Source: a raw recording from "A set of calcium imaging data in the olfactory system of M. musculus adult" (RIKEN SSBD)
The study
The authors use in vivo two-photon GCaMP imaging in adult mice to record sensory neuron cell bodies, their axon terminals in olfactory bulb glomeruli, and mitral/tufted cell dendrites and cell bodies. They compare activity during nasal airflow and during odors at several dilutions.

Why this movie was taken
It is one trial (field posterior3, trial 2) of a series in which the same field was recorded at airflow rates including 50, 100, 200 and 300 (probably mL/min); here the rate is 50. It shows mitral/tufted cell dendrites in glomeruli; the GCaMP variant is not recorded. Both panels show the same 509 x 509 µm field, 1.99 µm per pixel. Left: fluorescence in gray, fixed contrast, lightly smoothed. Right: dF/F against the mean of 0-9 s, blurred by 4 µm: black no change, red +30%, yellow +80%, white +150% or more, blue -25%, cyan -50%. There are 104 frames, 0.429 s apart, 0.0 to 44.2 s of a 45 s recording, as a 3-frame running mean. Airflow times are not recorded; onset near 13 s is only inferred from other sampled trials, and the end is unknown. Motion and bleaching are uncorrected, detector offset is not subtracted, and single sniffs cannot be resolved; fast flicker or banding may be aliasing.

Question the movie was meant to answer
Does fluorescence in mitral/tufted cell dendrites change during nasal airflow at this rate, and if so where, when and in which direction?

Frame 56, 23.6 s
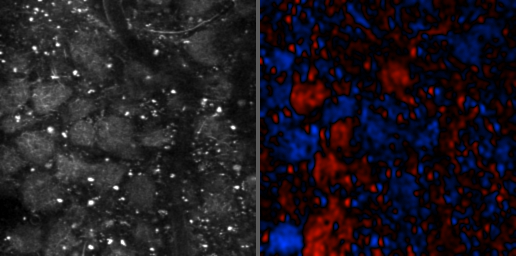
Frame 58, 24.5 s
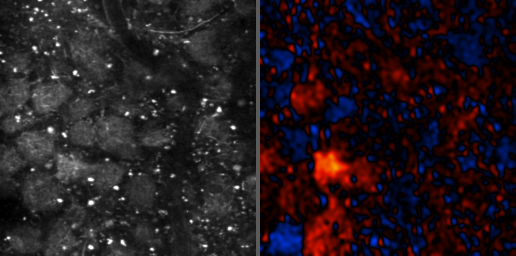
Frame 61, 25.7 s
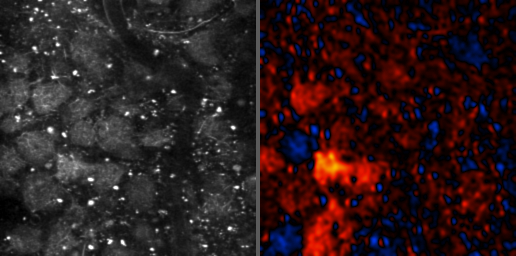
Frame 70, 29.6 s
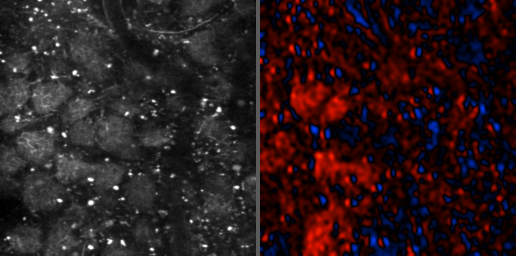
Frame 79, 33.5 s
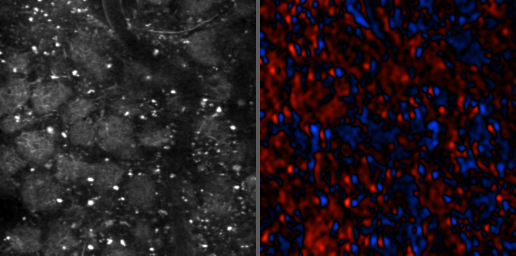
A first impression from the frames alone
Strong excitation appears about 11 s after onset, in a tuft that barely responded to onset. Seen: it rises from about 12% at 23.6 s to 44% at 24.5 s and 55% at 25.3 s, then fades over about 8 s. This is larger than any pre-flow swing and comes when the original responders are nearly spent. The notes report the same timing in five other trials. Established: in odor work some mitral/tufted cells respond to decreases in stimulus strength. Inference: an off-response to the end of airflow, through release from inhibition, rebound, or sensory neurons that sense falling flow or pressure. A mechanical off-signal at glomerular level would be notable.

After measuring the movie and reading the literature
Glomerulus lights up when airflow probably stops
In six of six recordings of one mouse olfactory-bulb field, the output dendrites of the same glomerulus light up about 10 seconds after airflow begins, probably because the flow has just stopped, but no flow record or varied flow duration was available to prove it.

The key test, changing how long the air flows and recording it, cannot be run on these files. What follows is therefore a secure observation with a probable, untested cause.

One glomerulus in the lower left of this field brightens late. Its mitral/tufted dendrites start to rise at about 23.6 s, peak at 44% at 25.3 s and fade by about 33 s. Pre-flow noise is 1.3%, and the same comparison at 27 other times never exceeds 2.1%. The late rise occurs in 6 of 6 movies at rates 50 to 300, with half-rise at 23.8-24.15 s, and exceeds the onset response in 6 of 6. The onset response is 13-24% raw but only 2-10% above the field median, so the first reader's 'barely responded' is fair. A weaker patch at the left edge also rises in 6 of 6, and more patches join at low rates.

Processing could not easily have made it. The three-frame running mean can move a start by about 0.4 s but cannot create a rise lasting seconds; the 4 µm blur cannot make a 45 µm patch; the 0-9 s baseline is quiet. Single-plane imaging leaves small focus shifts possible: puncta step by -5.4 to +2% in the other five movies. Display clipping affects absolute size, not timing.

Is it the end of airflow? In 2 of 6 movies another glomerulus stays active to the end and collapses in the frames where the tuft rises. The other four have no usable marker, and in two movies the tuft's detected start is 0.4-0.9 s earlier than usual. I put an OFF response at 85% and a fixed-delay onset response at 10%.

The mechanism is not shown. Release from inhibition is plausible, but average activity during flow is only -2.4 to +1.0%, with single-frame dips to -6.5%. The tuft rises before the suppressed glomerulus recovers in 6 of 6, by only 0.4 s in one. Response size falls with flow rate (44-61% at 50; 34, 28, 25% at 100, 200, 300), which disfavours sensory neurons reporting the size of the drop; yet higher rates have one trial each, order is unknown, and baseline brightness also varies. Odor carried or restored by the air remains possible.

The nearest paper opened reports OFF responses after odor in juxtaglomerular cells and about 2% of glomerular regions, with duration controls; another finds mitral/tufted responses to odor decrements. Airflow alone is known to affect mitral/tufted firing. What remains new is airflow as the stimulus and mitral/tufted dendrites as the site, in one glomerulus of one field. The likely source and a second airflow paper could not be read, and either may already show it.

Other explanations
1. Late response at fixed delay from onset: not excluded because duration never varies. Against it, the collapse of another glomerulus at the same frames in 2 of 2 usable movies. About 10%.
2. Spontaneous event or noise: 6 of 6 repeats at one time, above every sham window. Under 1%.
3. Motion, focus or bleaching: small smooth drift, single-glomerulus shape; puncta steps of -5.4 to +2% show small changes but run down, not up, at 200-300, where the tuft still rises. About 2%.
4. Field-wide rebound: real, 5-8% in the vessel background at low rates, but removing the field median leaves 27-57%. About 2%.
5. Odor cause (contaminated line air, or ambient odor returning): not testable, about 20%; would be an OFF response but not a mechanical one (overlaps with the mechanisms above).
6. Sensory neurons reporting the size of the fall: predicts more response at higher rate; the reverse is seen over six trials (Spearman -0.94). But rate groups are 3, 1, 1, 1 trials and trial order is unknown, baseline brightness also tends to be lower at 200-300, and the ON part falls too, so drift or fatigue could mimic the gradient.

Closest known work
Nearest: PMC3578271 (opened). OFF calcium responses in juxtaglomerular cells and in about 2% of 91 responding glomerular regions after odor, verified by varying duration. Same: glomerular OFF calcium transient. Differs: odor and juxtaglomerular cells; here airflow and M/T dendrites. What is left as new is only the stimulus (airflow without added odor) and the cell type, in one glomerulus, without the duration test.
PMC6397952 (opened): some M/T cells respond to odor concentration decrements, total flow constant. Differs: odor, single-sniff spiking.
PMC3027679 (opened): deodorized airflow versus none in rats changes M/T activity in 12 of 45 cells. Passages read report no burst at flow end.
PMC12506969 (opened): bulb interneuron calcium rises with airflow rate, then returns to baseline; no offset response in passages read.
PMC13116878 (opened): glomerulus-specific basal activity; cites Iwata 2017 for airflow responses. No offset response in passages read.
PMC8059884 (opened): presynaptic glutamate accompanies most M/T odor dynamics; a lead towards sensory origin. Odor only.
PMC8127944 (opened): plume responses; offset avoided in analysis.
Wu et al. 2017, PMC6596515: tried, not in the open collection. Iwata 2017: not found.

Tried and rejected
Decoding from the gray panel alone: its black point inflates dF/F. Locating flow end by steepest fall in every trial: usable only at 200 and 300. Calling the tuft an ON-OFF glomerulus: withdrawn, because its ON part is only 2-10% above the field median. Saying suppression during flow never exceeds 2-3%: true of averages only; single frames reach -6.5%. A shared OFF map at all rates: correlation 0.86-0.92 among 50 trials but 0.31-0.54 between 50 and 200-300, since falling ON responders dominate there. Bleaching, splice, drift and noise: rejected as causes. The sixth other movie (200_2) exceeded the five-movie limit. Source searches failed.

